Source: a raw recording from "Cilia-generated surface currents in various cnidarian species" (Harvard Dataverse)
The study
The authors applied concentrated fluorescent beads (63-75 µm or 1-5 µm) to live cnidarians of many groups (corals, anemones, octocorals, hydrozoans, jellyfish and others) and filmed them, usually three specimens or colonies per species. No treatments or controls are recorded.

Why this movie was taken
It is one recording of a species survey. It shows live Stichopathes sp., colony #1, a whip black coral (unbranched axis with six-tentacled polyps; general knowledge). Magnified colour-camera footage; red fluorescence lighting and 63-75 µm beads are inferred from the same-named video. Beads are bright dots, clumps or, out of focus, discs; tissue tints depend on lighting. Cilia are not labelled. It comes from the authors' Imaris file, probably another take or time segment than the deposited videos. Time of bead application and orientation are unknown; other objects may be substrate, dish or tools. The round black border is the edge of the optics. About 22 µm/pixel (inferred); frames 0.1333 s apart (unverified), 0-44.3 s of a 67 s sequence, every second frame kept. Beads can also move by sinking, leftover flow or animal movement, or stick in mucus; whole-view shifts and focus changes can come from the camera.

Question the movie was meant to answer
Do beads move along the colony surface, and if so where, in which direction and how fast?

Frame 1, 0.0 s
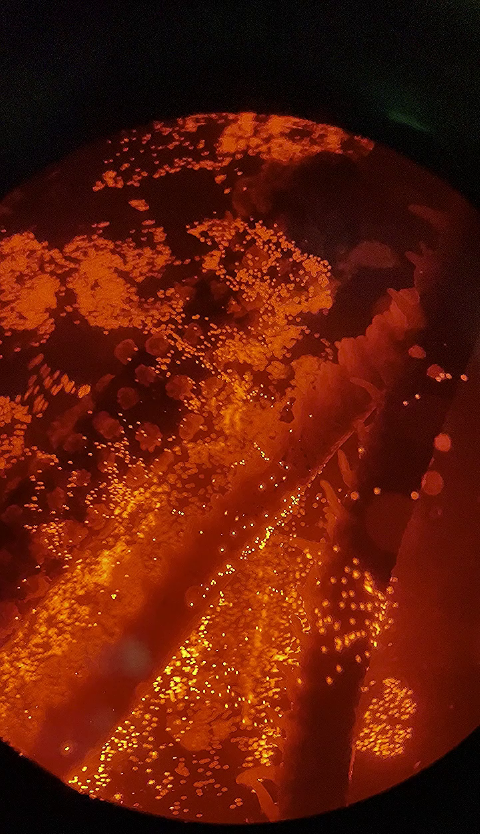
Stichopathes is a colony of small polyps joined by thin living tissue over an unbranched, horny axis. Polyps sit along one side of the whip only, each with six tentacles that catch plankton and particles; the other side is bare. In this genus cilia cover the tentacles and the tissue between polyps, and drive near-surface water at about 0.3 mm/s on average, with a strong flow along the polyp-free side toward the tip (PMC13319206). The beads, probably 63-75 µm, act as stand-ins for food or sediment. Steady travel hugging the tissue, distinct from sinking or leftover flow, would point to such transport, though cilia cannot be seen here.

Two lengths of whip lie in view and converge at one end. The diagonal one carries blurred, scalloped polyps on its outer margin and has a smooth margin toward the gap. The dark one has extended, finger-like tentacles facing the gap and a smooth outer edge. Sharp beads line the diagonal strand's smooth edge, which is itself in focus, so many are probably near tissue height. A thick bed of beads fills the gap, and a looser patch lies over the dark strand. Lobed rosettes beyond the diagonal strand are probably polyps or other structures on a neighbouring mass rather than beads. One frame cannot show which beads move.

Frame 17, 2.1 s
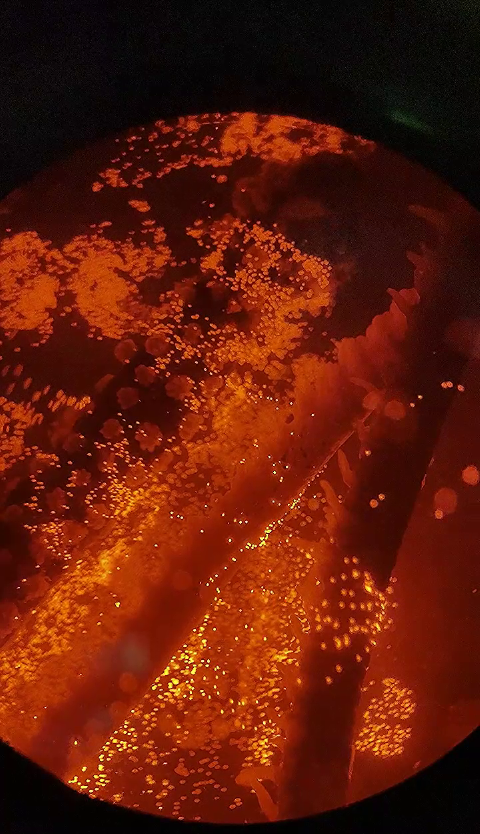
Particles are already being carried along the colony's surface. About a dozen sharp beads on the diagonal strand's smooth edge travel toward where the strands converge, mostly at 0.1-0.2 mm/s and up to 0.34 mm/s if the inferred scale and timing hold. None there moves appreciably the other way, although many others stay put, perhaps held in mucus or settled. This direction and speed fit the ciliary flow reported along the polyp-free side in this genus (PMC13319206), though a return eddy is not yet excluded.

Water farther out behaves differently. Two out-of-focus beads beside the dark strand's upper part move obliquely toward the convergence and come to overlap it in projection, at about 0.6 to 0.7 mm/s. Beads beyond the dark strand's smooth edge instead drift away from the convergence at 0.2-0.45 mm/s, and sharper ones over the stem creep more slowly. Such different paths rule out simple sinking or a whole-view shift.

In the gap between the strands, most beads stay put and the few that shift mainly creep away from the convergence, against the edge stream. The tentacles hold their posture, so muscular bending does not drive this transport.

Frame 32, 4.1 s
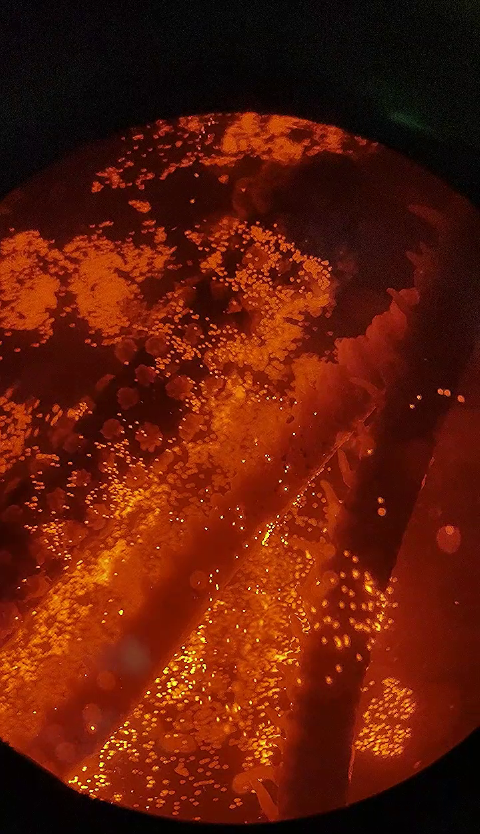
The stream along the diagonal strand's smooth edge continues and is faster in places. Fourteen tracked beads move toward the convergence, at a median near 0.18 mm/s and up to 0.43 mm/s (inferred scale and timing), against two creeping the other way. The bead-lined edge is therefore a moving file as well as a resting place, even though many beads beside it remain stuck.

The blurred pair seen approaching the strands now passes over their meeting point and continues roughly back along that edge, at 0.5 to 0.6 mm/s, opposite to the sharp beads beneath. Water at another height thus runs against the file, so the file is not simply dragged by that outer current. A cilia-driven layer close to tissue would fit. Beyond the dark strand, a strongly defocused bead slides past a sharper one at roughly twice its speed, so those two probably lie at different depths.

Beads in the gap mostly rest, and those that move creep away from the convergence at under 0.2 mm/s. The patch of beads on the floor beyond the dark strand stays fixed. The tentacles show no feeding or withdrawal response.

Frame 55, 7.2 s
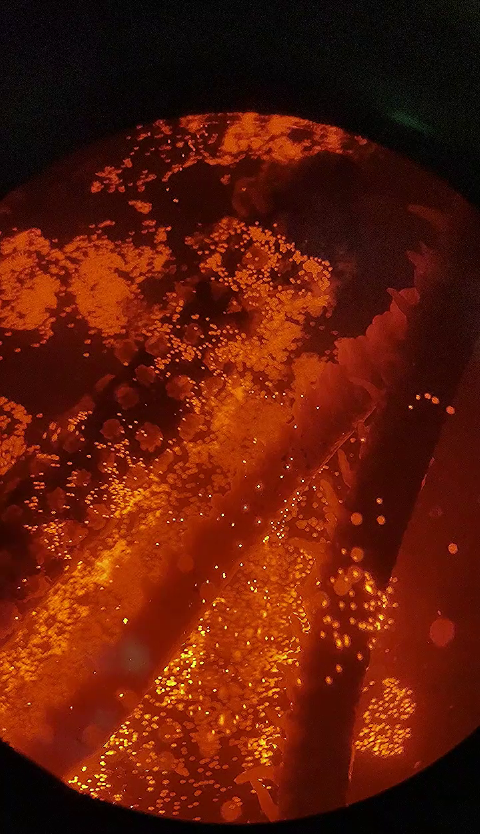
The smooth edge of the diagonal strand keeps conveying beads toward the convergence. Nineteen move that way at a median of 0.15 mm/s, with the fastest at 0.35-0.4 mm/s (inferred scale and timing), and only two drift back. Some beads leave a clump on this edge and join the file, which is why the clump loosens. The stream is narrow: beads a few tenths of a millimetre into the gap are still or creep the opposite way, as expected if a surface layer drives it and water returns through the gap.

Outer water stays sheared. Beyond the dark strand's smooth edge, a strongly defocused bead runs about 2 mm away from the convergence near 0.7 mm/s, while a sharper bead that first overlapped it covers less than a fifth of that distance. Over the dark strand, several blurred beads move from its tentacles toward its smooth edge at roughly 0.1 to 0.2 mm/s, and three beads farther up creep toward the tentacles.

Those crossing paths probably mean layered circulation, part of which may be leftover swirl. The tentacles show no sweeping or contraction, so muscle is unlikely to drive either movement.

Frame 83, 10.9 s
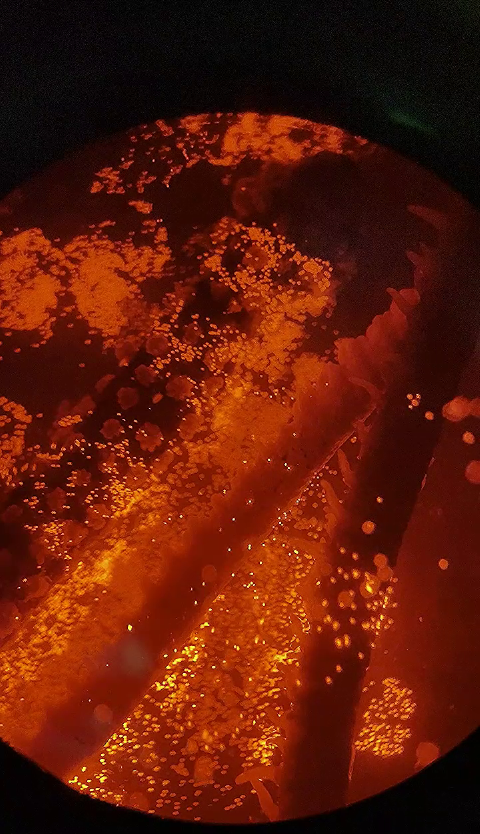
Surface transport along the diagonal strand is sustained. Twenty tracked beads beside its smooth edge move toward the convergence at about 0.12 mm/s, three of them above 0.3 mm/s (inferred scale and timing), with one moving back. Beads travelling just over the strand's body mostly share this direction, while those in the gap creep the other way, so the moving layer follows the tissue.

Over the dark strand, beads pass in opposite directions within one small area. A blurred bead drifts away from the tentacled margin while a sharper one creeps toward it, and they end up overlapping at probably different heights. Several other blurred beads keep moving across the stem toward its smooth edge at 0.15 to 0.2 mm/s. Sharper beads resting on that stem also shift the same way by a fraction of a millimetre, thinning the patch.

The fast bead beyond this strand continues at about 0.75 mm/s, so the outer stream has not decayed. Its direction opposes the file on the diagonal strand, which makes that stream an unlikely direct driver of the file. Tentacle posture is unchanged.

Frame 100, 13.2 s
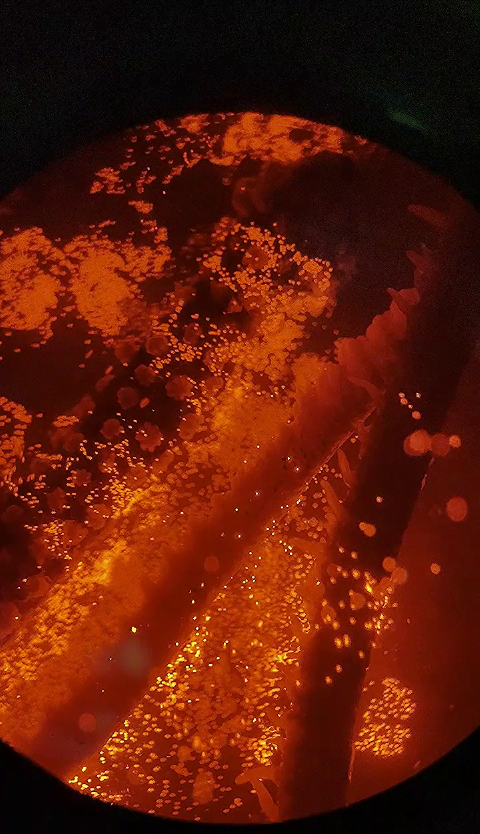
The diagonal strand goes on moving beads along its smooth edge toward the convergence, sixteen of them at a median of 0.15 mm/s and up to 0.37 mm/s (inferred scale and timing), with only one moving back. Neighbours that stay fixed beside the moving ones are probably held by mucus or contact. The same direction and pace have now lasted 13 s, which fits a surface that keeps pumping, most simply by cilia.

The gap supplies new particles to this edge. Some sharp beads leave the dark strand's tentacled side and cross toward the diagonal strand at about 0.05 to 0.1 mm/s. Others creep away from the convergence, so water in the gap probably circulates slowly between the two whips.

Beyond the dark strand, newly arrived blurred beads move obliquely toward it and away from the convergence at 0.4 to 0.5 mm/s, and a small cluster over its upper part creeps toward the tentacles at about 0.1 mm/s. Blurred beads at its tentacled margin continue across the stem, and the two overlapping beads begin to separate, supporting passage at different heights. The tentacles barely change.

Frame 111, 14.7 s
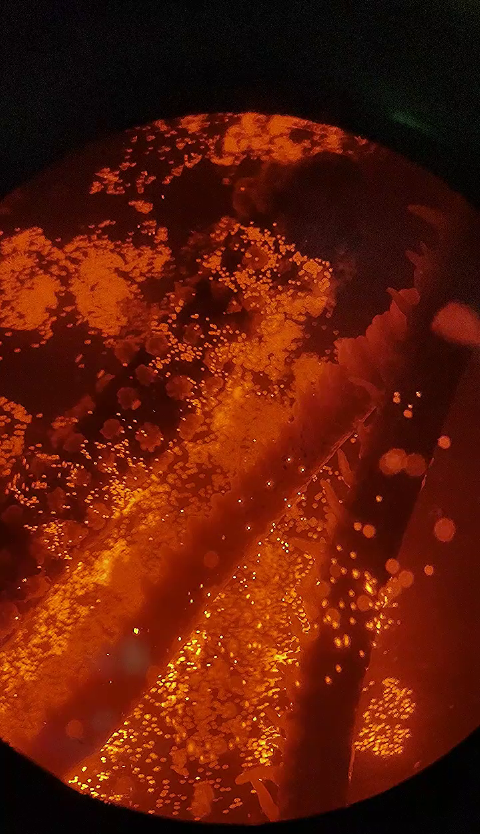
Beads continue in single direction along the diagonal strand's smooth edge. Nine move toward the convergence at a median near 0.19 mm/s, the fastest at 0.4 mm/s, and none moves appreciably back (inferred scale and timing). Near-surface ciliary flow measured in this genus averages 0.34 mm/s (PMC13319206). Large beads that touch mucus or lie partly outside the moving layer would be expected to lag behind it.

The outer water is renewed from outside and moves quite differently. A large defocused body, perhaps a bead or mucus aggregate, enters at roughly 0.7 mm/s and heads across the dark strand toward the polyps near the convergence. A blurred pair crosses obliquely onto the dark strand near 0.45 mm/s, passing slower, sharper beads. Blurred beads at that strand's tentacled margin still move toward its smooth edge at about 0.1 mm/s as another approaches from outside.

The tentacles hold their posture, so sweeping is unlikely to drive any of this. A few beads in the gap keep edging from the dark strand toward the diagonal strand's edge, feeding the file.

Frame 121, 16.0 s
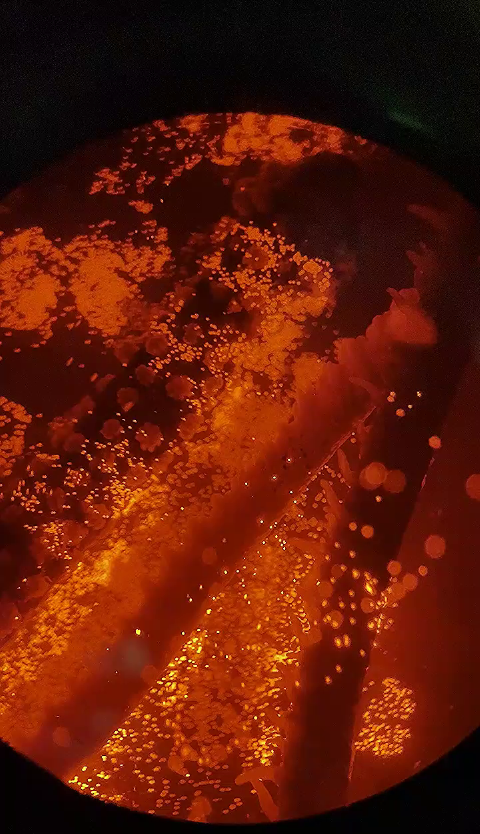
A fast layer of outer water now crosses the polyps, while the surface stream beneath keeps its own course. The large defocused body travels steadily at about 0.75 mm/s (inferred scale and timing) until it overlaps the tentacles near the convergence. They neither bend nor close, and the body does not slow clearly, so this is not evidence of capture; its strong blur suggests it passes at another depth.

Along the diagonal strand's smooth edge, eleven beads move toward the convergence at a median of 0.13 mm/s, one of them at 0.45 mm/s, and none drifts appreciably back. The outer layer meanwhile runs sideways or away from the convergence. Sustained flow confined to the tissue edge favours ciliary transport over one bulk current carrying everything.

The blurred pair continues obliquely across the dark strand near 0.4 to 0.5 mm/s, while the small cluster beside it creeps toward the tentacles at about 0.1 mm/s. Lower on this strand, beads crossing the stem and one arriving from outside draw closer together. Most of the bead bed in the gap stays in place.

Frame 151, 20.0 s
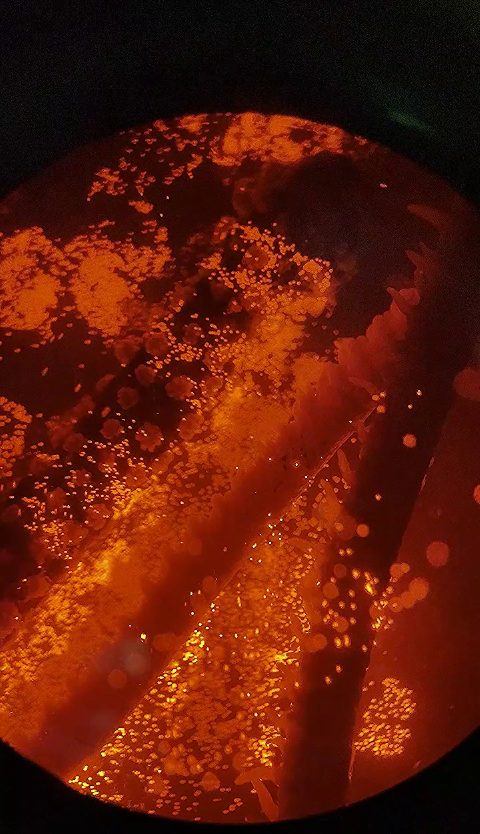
The large body's path now argues against capture. It passes over the tentacles near the convergence at about 0.7 mm/s (inferred scale and timing), fades within a few seconds, and leaves the tentacles still, so it was probably carried past at another depth. The blurred pair slows from about 0.5 to 0.3-0.4 mm/s as it reaches the dark strand's tentacles. Drag near tissue could explain this, but so could entry into a slower layer.

The diagonal strand's smooth edge keeps conveying beads toward the convergence. Ten move along it, three of them at 0.35-0.37 mm/s, and none runs appreciably back. Other sharp beads take a transverse path: they leave the dark strand's tentacles, cross the gap at about 0.1 mm/s and approach that edge. This does not contradict surface transport; it suggests that the gap's circulation delivers particles to the moving layer.

The small cluster finishes its creep across the dark strand and now reaches its tentacled margin, where the two strands meet. Beads from outside still arrive obliquely at 0.3 to 0.4 mm/s, and one joins the group beside that strand in projection.

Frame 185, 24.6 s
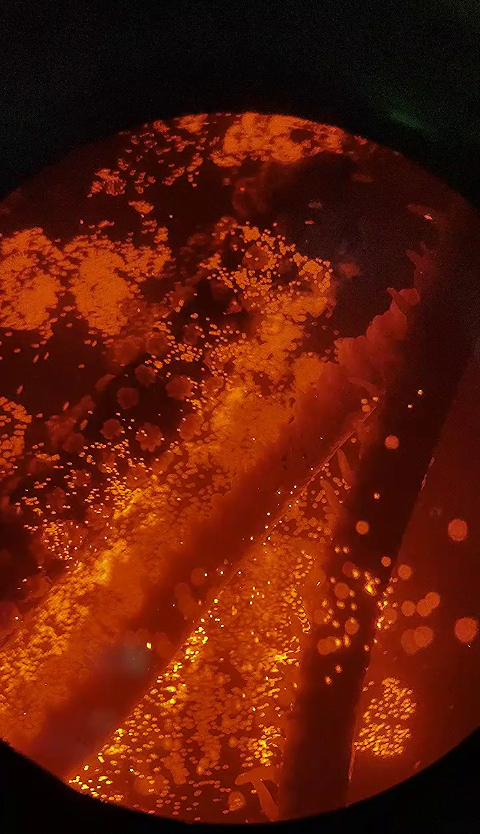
The colony's surface stays active while outer water keeps dividing between layers. Fourteen beads beside the diagonal strand's smooth edge move toward the convergence, now at a median of only 0.11 mm/s and up to 0.24 mm/s (inferred scale and timing); one moves back. The slower pace may mean that the beads left there are more loosely held by mucus, or lie farther from the tissue, rather than that pumping has changed. Beads still cross the gap from the dark strand's tentacles to this edge at about 0.1 mm/s.

A new, strongly defocused body crosses the dark strand obliquely toward the convergence at about 0.55 mm/s, then fades over the tentacles without a visible catch. Beyond that strand, blurred beads move away from the convergence, one at nearly 0.5 mm/s past slower neighbours. Beyond the polyps at the converging end, others cross at 0.4 to 0.7 mm/s.

This faster outer water does not follow the edge, so at least two flows coexist: a variable bulk current and a slow, narrow stream bound to the tissue. The tentacles hold still.

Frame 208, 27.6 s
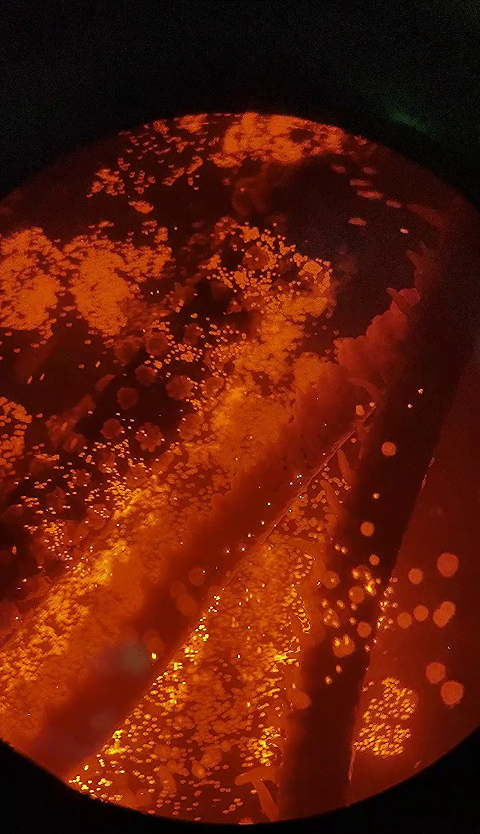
The narrow stream on the diagonal strand strengthens slightly. Sixteen beads along its smooth edge move toward the convergence at a median of 0.14 mm/s, the fastest at 0.35 mm/s (inferred scale and timing), against one moving back. Sharp beads continue to leave the dark strand's tentacled side and cross the gap at 0.1 to 0.16 mm/s. On arrival, some turn along the edge, so the two whips share one small circulation.

A separate bulk current now reaches the outer side of the colony. Beads beyond the diagonal strand's polyps drift toward it at about 0.15 to 0.2 mm/s, and some sharp ones start to pass over the strand toward its smooth side. Beyond the polyps at the convergence, many blurred beads cross together at about 0.6 mm/s.

Outside the dark strand, two blurred beads that overlapped pull apart, one at about 0.45 mm/s and the other at 0.3 mm/s, both heading away from the convergence. At its tentacled margin, blurred beads again move across the stem at 0.1 to 0.15 mm/s. The tentacles show no capture or sweeping.

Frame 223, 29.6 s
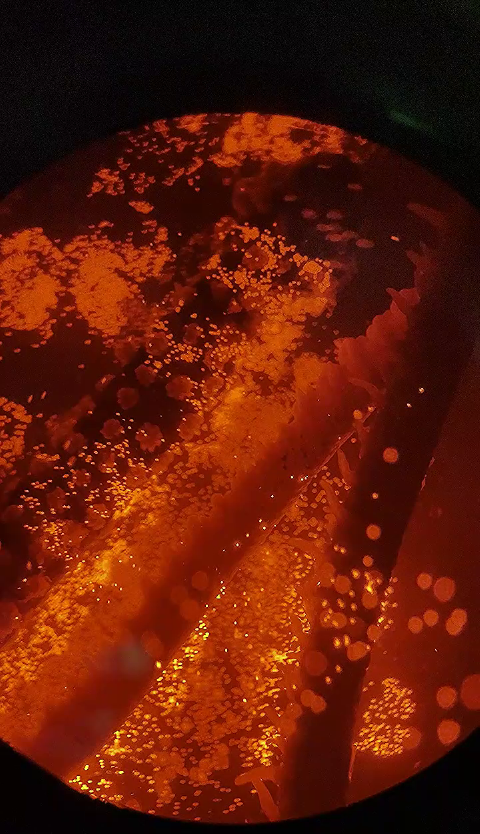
Bulk water and the tissue-bound stream now clearly move in different directions. Beyond the polyps at the convergence, a group of blurred beads crosses together at about 0.6 mm/s (inferred scale and timing), and beads beyond the diagonal strand move toward it at about 0.2 mm/s. Such broad, coherent motion suggests bulk flow rather than pumping by individual polyps. Along the smooth edge on the strand's other side, eleven beads still move toward the convergence at a median of 0.13 mm/s and up to 0.34 mm/s, with two creeping back. A surface driver such as cilia explains why this file ignores the current above it.

Outside the dark strand, smaller, moderately blurred beads drift obliquely away from it at about 0.12 to 0.15 mm/s, while most larger, blurrier ones run away from the convergence at 0.3 to 0.5 mm/s. These therefore probably lie in different layers, although one large, blurred pair moves only at about 0.16 mm/s.

At the dark strand's tentacled margin, one strongly blurred bead slides along at about 0.3 mm/s while others cross the stem. The tentacles hold their posture.

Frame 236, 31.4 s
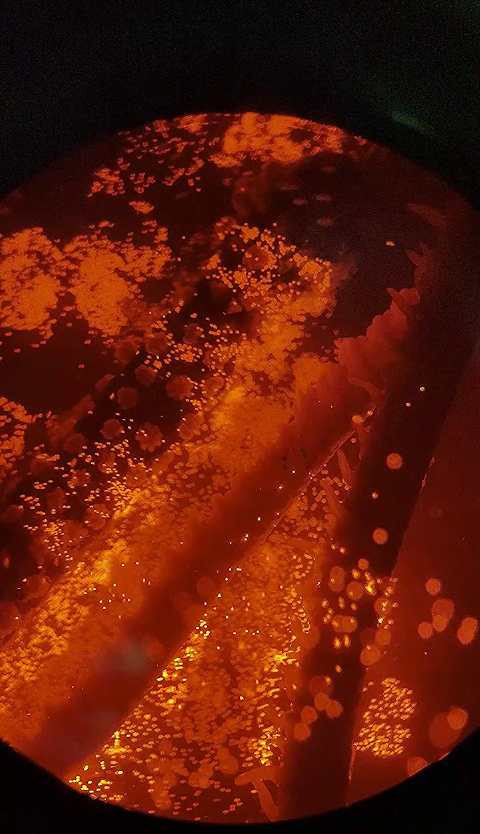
Water crosses the dark strand somewhat faster, from its tentacles over the stem toward its smooth edge. Four blurred beads beside or emerging from over the tentacles take this path at about 0.2 mm/s (inferred scale and timing), compared with 0.1 to 0.15 mm/s earlier. A larger disc among them instead runs mainly along the tentacled margin at about 0.3 mm/s. The tentacles hold still, so sweeping does not explain this; tentacle cilia or the bulk current could.

That bulk current also presses on the other whip. Beads beyond the diagonal strand approach it at 0.2 to 0.3 mm/s, and several sharp ones pass over it toward its smooth side. Even so, thirteen beads beside that smooth edge keep moving toward the convergence, at a median of 0.12 mm/s and up to 0.34 mm/s, with none running appreciably back. Flow across the whip therefore does not abolish flow along it.

Outside the dark strand, a very defocused body slants inward at nearly 0.6 mm/s, crossing a smaller bead that moves obliquely outward at about 0.3 mm/s. Sharp beads also cross the gap toward the diagonal edge at about 0.2 mm/s, faster than before.

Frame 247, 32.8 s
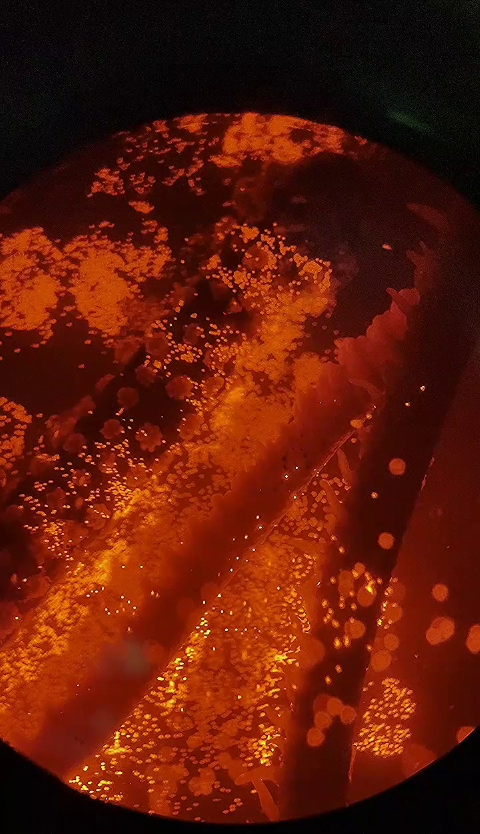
Both whips now have water passing over them from the polyp-bearing to the bare side. Over the dark strand, the four blurred beads keep their spacing as they cross the stem at roughly 0.24 mm/s (inferred scale and timing), while others higher up manage only about 0.12 mm/s. Over the diagonal strand, beads travel obliquely toward the smooth side at 0.2 to 0.3 mm/s. The similar motion around separate whips suggests a shared bulk current, to which tentacle cilia could add.

The stream along the diagonal strand's smooth edge persists within this crossflow. Ten beads there move toward the convergence at a median of 0.16 mm/s and up to 0.35 mm/s, against three creeping back. Sharp beads cross the gap from the dark strand's tentacles toward that edge at 0.15 to 0.2 mm/s, in the opposite sense to the beads arriving over the strand, so the edge lies where two supplies meet.

Farther out, the very defocused body still slants inward at about 0.6 mm/s, and a large disc slides over slower beads without carrying them along. The tentacles hold still.

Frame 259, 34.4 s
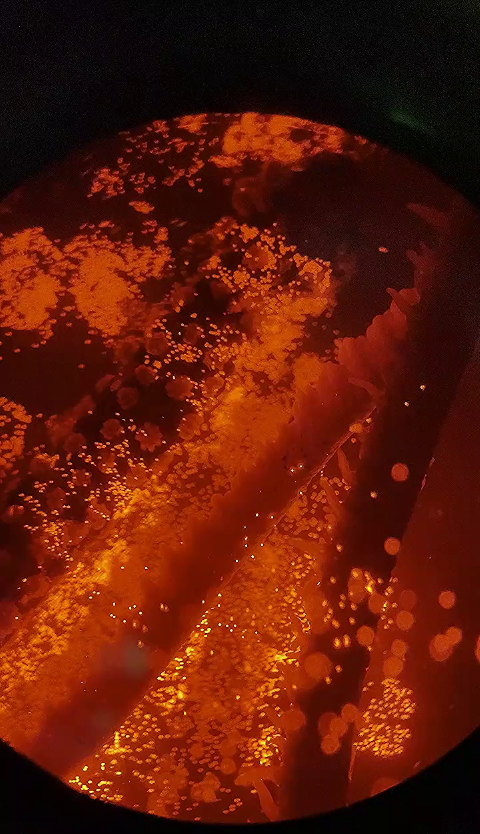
The crossflow strengthens on the colony's outer side. Beads beyond the diagonal strand now approach it at 0.3 to 0.4 mm/s, and several pass over it to the smooth side at 0.2 to 0.3 mm/s (inferred scale and timing). The lobed rosettes there stay fixed, so they are attached structures and not slow beads.

Along the smooth edge, ten tracked beads continue toward the convergence at a median of 0.14 mm/s and up to 0.27 mm/s, with three drifting back. Because the crossflow pushes toward the gap and away from the convergence, it should oppose this file rather than drive it. Ciliary pumping by the tissue remains the simplest cause.

Water keeps crossing the dark strand too. The four blurred beads hold their formation at about 0.25 mm/s, and the leading one reaches the fixed floor patch in projection, probably passing at another height. Two larger, fainter discs beside them run mainly along the margin. Blurred beads nearer the convergence drift outward at only 0.1 to 0.15 mm/s. The tentacles show no sweeping that could produce this.

